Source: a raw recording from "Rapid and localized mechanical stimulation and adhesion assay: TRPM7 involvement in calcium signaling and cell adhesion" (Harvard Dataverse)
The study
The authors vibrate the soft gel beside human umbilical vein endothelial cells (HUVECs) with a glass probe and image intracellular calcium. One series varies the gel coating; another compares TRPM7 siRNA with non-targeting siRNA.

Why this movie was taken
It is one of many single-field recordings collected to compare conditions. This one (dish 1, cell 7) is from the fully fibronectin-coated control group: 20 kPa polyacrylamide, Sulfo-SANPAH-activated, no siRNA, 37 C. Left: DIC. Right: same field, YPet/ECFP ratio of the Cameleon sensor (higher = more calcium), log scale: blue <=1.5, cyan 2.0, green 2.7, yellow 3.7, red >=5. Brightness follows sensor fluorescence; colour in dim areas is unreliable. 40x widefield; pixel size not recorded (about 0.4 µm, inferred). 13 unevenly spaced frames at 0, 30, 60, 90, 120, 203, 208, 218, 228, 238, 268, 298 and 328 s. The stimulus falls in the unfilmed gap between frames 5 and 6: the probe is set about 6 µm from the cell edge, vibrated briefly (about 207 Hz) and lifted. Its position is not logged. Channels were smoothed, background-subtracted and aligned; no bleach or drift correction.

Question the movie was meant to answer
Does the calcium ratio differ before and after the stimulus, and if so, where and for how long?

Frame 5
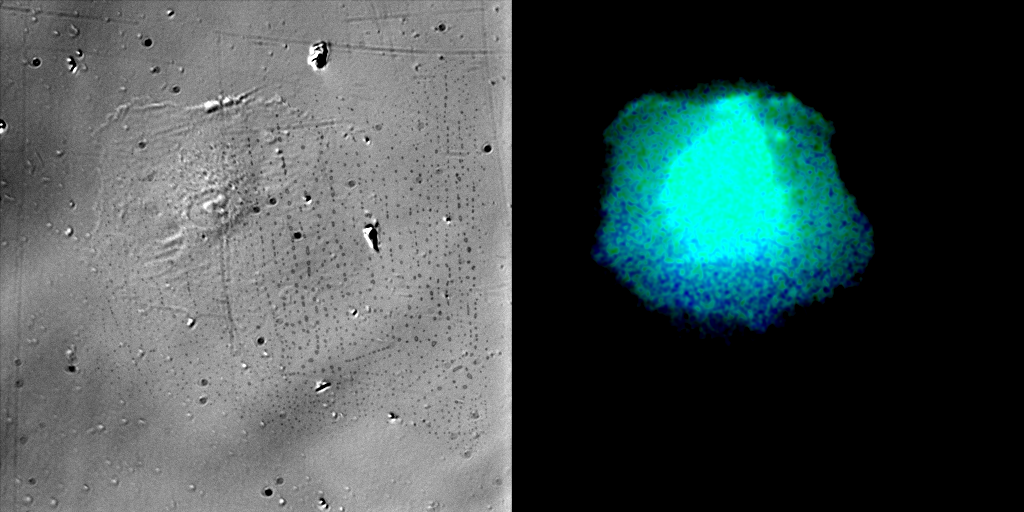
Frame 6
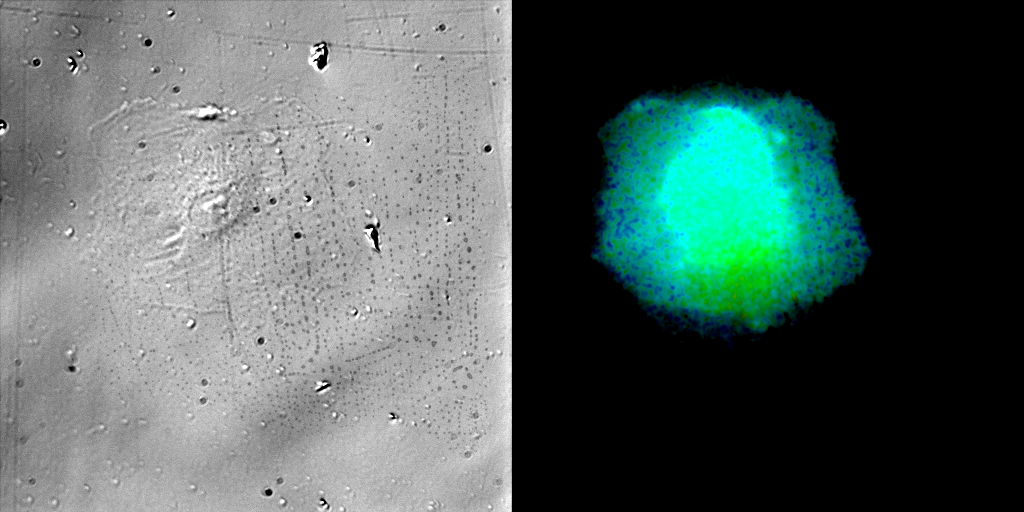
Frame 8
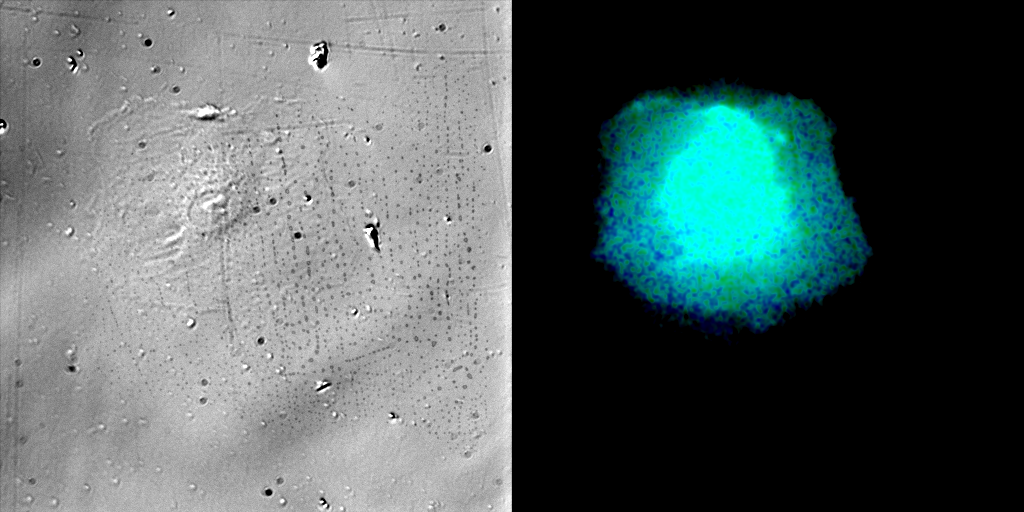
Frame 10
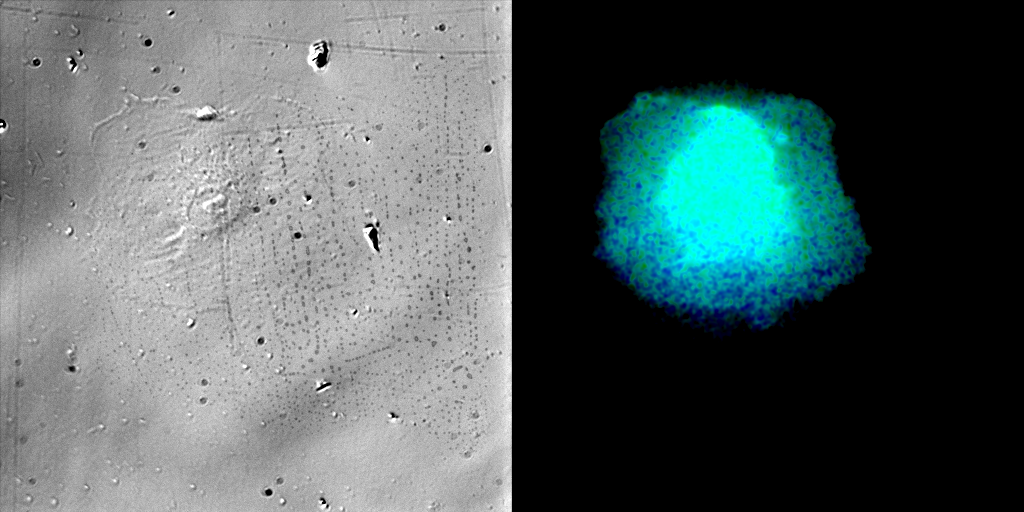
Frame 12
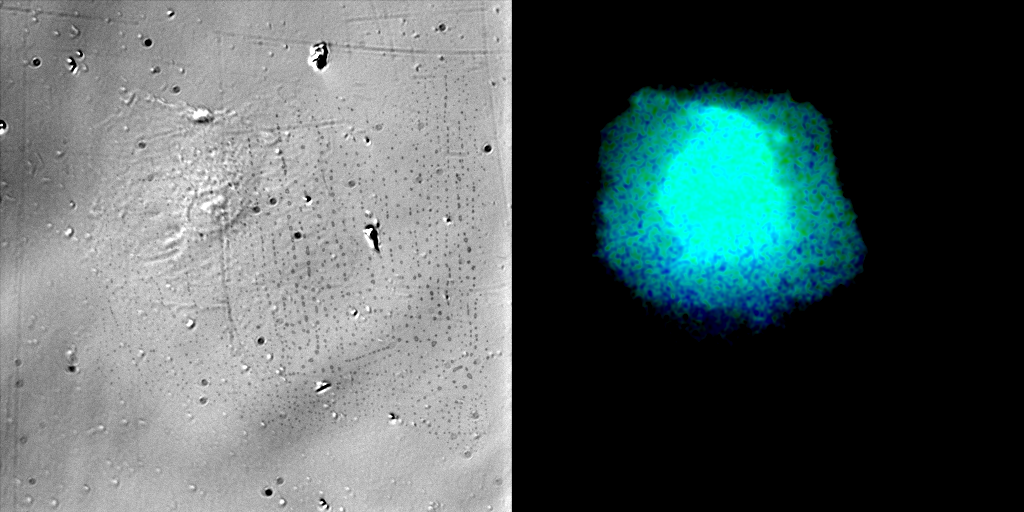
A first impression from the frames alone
Calcium rise confined to one sector, clearing in place in a fast and then a slow phase. Seen: frame 6 has a coherent raised-ratio patch absent from all five baseline frames. It loses about 60% of its elevation by the next frame (5 s), about three quarters by 15 s, and is at baseline by 35 s. It shrinks and dims without travelling, and the flanking lamella at the same distance from the nucleus stays near rest. Inference: a brief local source, closed or nearly closed by 203 s, with little regenerative ER release. The slow tail would fit unloading buffers or a weak residual leak, though sensor kinetics may also shape it.

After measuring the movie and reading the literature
Local calcium rise fades where it began
After the gel beside this blood-vessel cell was briefly vibrated, calcium sensor signal was raised in only one side of the cell and faded there almost completely within about 35 seconds, a local response that the authors already describe as typical.

A flat endothelial cell sits quietly for two minutes with a steady calcium ratio. The gel beside it is then vibrated off camera. In the first frame afterwards the lamella opposite the ruffled margin is raised: 1.89 to 2.63 in a fixed disk, baseline SD 0.010. The first reader saw this correctly. The patch loses 53-58% of its excess in 5 s and 75% in 15 s and is near baseline at 35 s, with its centre shifting by under 5 px. One detail is overstated: adjacent sectors rise by roughly half as much, so the rise is graded; the far third does not rise.

Artefacts are unlikely. DIC brightness jumps between frames 5 and 6, the far ruffle retracts and the upper-cell ratio drifts slightly down, but these persist while the patch fades, and field shift is below a pixel. The smoothing is far finer than the patch. Inferred channel changes in the patch are antiparallel under two of three brightness rules, but not clearly so on the right flank; raw channels would settle this.

The phenomenon is ordinary for this experiment. By the group's earlier rule, 4 of 6 cells, this one included, are local and 2 of 6 are global. Only 2 of 6 show the rapid 60% fall; larger responses fall more slowly or first grow. The source paper calls a transient near the probe, weaker farther away, the usual response. What is left over is the decay and spread of one cell.

The mechanism is untested here: there is no sham, probe position, calcium-free or ER-block movie. Local entry and quick removal fit, because whole-cell excess falls along with the patch, and published inhibitors support entry. That the source had closed by 203 s, and that ER release was small, are inferences. A resealing wound could look alike. One exponential does not fit the five points to 35 s, but the fast component of a two-exponential fit is shorter than the sampling, so two phases are possible and not established.

One thing was missed. At 268 s the same sector rises again at about 18% of the original pattern, correlation 0.86. After removing brightness and position trends it weakens to 12%, correlation 0.55, against up to 5% in baseline frames. It is one frame, it coincides with a change of frame interval, and 0 of 3 other confined cells show a clear isolated return. I treat it as a lead only.

Decisive experiment: fast imaging through the vibration with raw channels, a sham approach, and a membrane-impermeant dye to separate wounding from channels.

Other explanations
1. Membrane wounding and resealing instead of channels: unresolved, roughly 25%. For: laser-wounded MCF7 cells show local influx that clears after closure at 5-7 s. Against: published gadolinium and streptomycin effects, no visible bleb at the patch. A dye test is needed.
2. Local ER release instead of entry: about 10%, not testable here.
3. Focus, drift, illumination or motion artefact: about 3%. For: DIC brightness jumps from 135 to 164 between frames 5 and 6 and stays, DIC sharpness rises 51 to 56, the opposite ruffle retracts, and the unsaturated upper-cell ratio drifts from 2.10 to 2.04-2.08. Against: these persist while the patch fades; field shift is below 1 px from frame 5 to 6; upper-cell V stays within about 2%.
4. Diffusion alone: about 5%. Against: flanks fall together with the patch and whole-cell excess falls.
5. Sensor kinetics: could shape the tail; cannot create the one-sided pattern.

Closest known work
PMC4422584 (opened, passages and record): nearest. Same cells, sensor, device and recordings; localized transient reported as typical. Left over: the decay numbers and graded flanks of this cell, descriptive only.
PMC3203865 (opened, passages): earlier device with horizontal vibration, HUVEC, same sensor; local responses in 20% of controls, defined as far-side rise below half of near-side. By that rule, 4 of the 6 cells here are local. Differs in probe geometry; no decay phases in the passages read.
PMC7895973 (opened, passages): laser wounds in MCF7, local rise that clears after closure. Different injury, cell and sensor.
PMC8429465 (not opened, abstract seen in search): TRPM7 entry at membrane microdomains, drug stimulus.

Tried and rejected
Drift: below 1 px in all frames; local DIC flow does not locate the probe. Repeated frames: none, every frame difference above 6 grey levels. Ratio clipping: at most 1% of patch pixels, frame 6 hue maximum 3.3. Brightness saturation: unsaturated pixels give the same rise. Selection bias: frame 7 mask. Could processing have produced it? Smoothing of 1.5 px is far smaller than the roughly 80 px patch, and per-frame background subtraction would act all round the cell margin, not on one sector; no projection or averaging is involved. Sequential YPet and ECFP exposure during a fast fall, and a peak hidden in the 83 s gap, can bias amplitude and early decay. Correction to my first report: I blamed the poor fits mainly on the 268 s point; refitting without it shows that the single-exponential misfit remains. A check failed and was repeated as a check. Searches returned no paper on a same-site return after gel vibration; they cover titles and abstracts only.

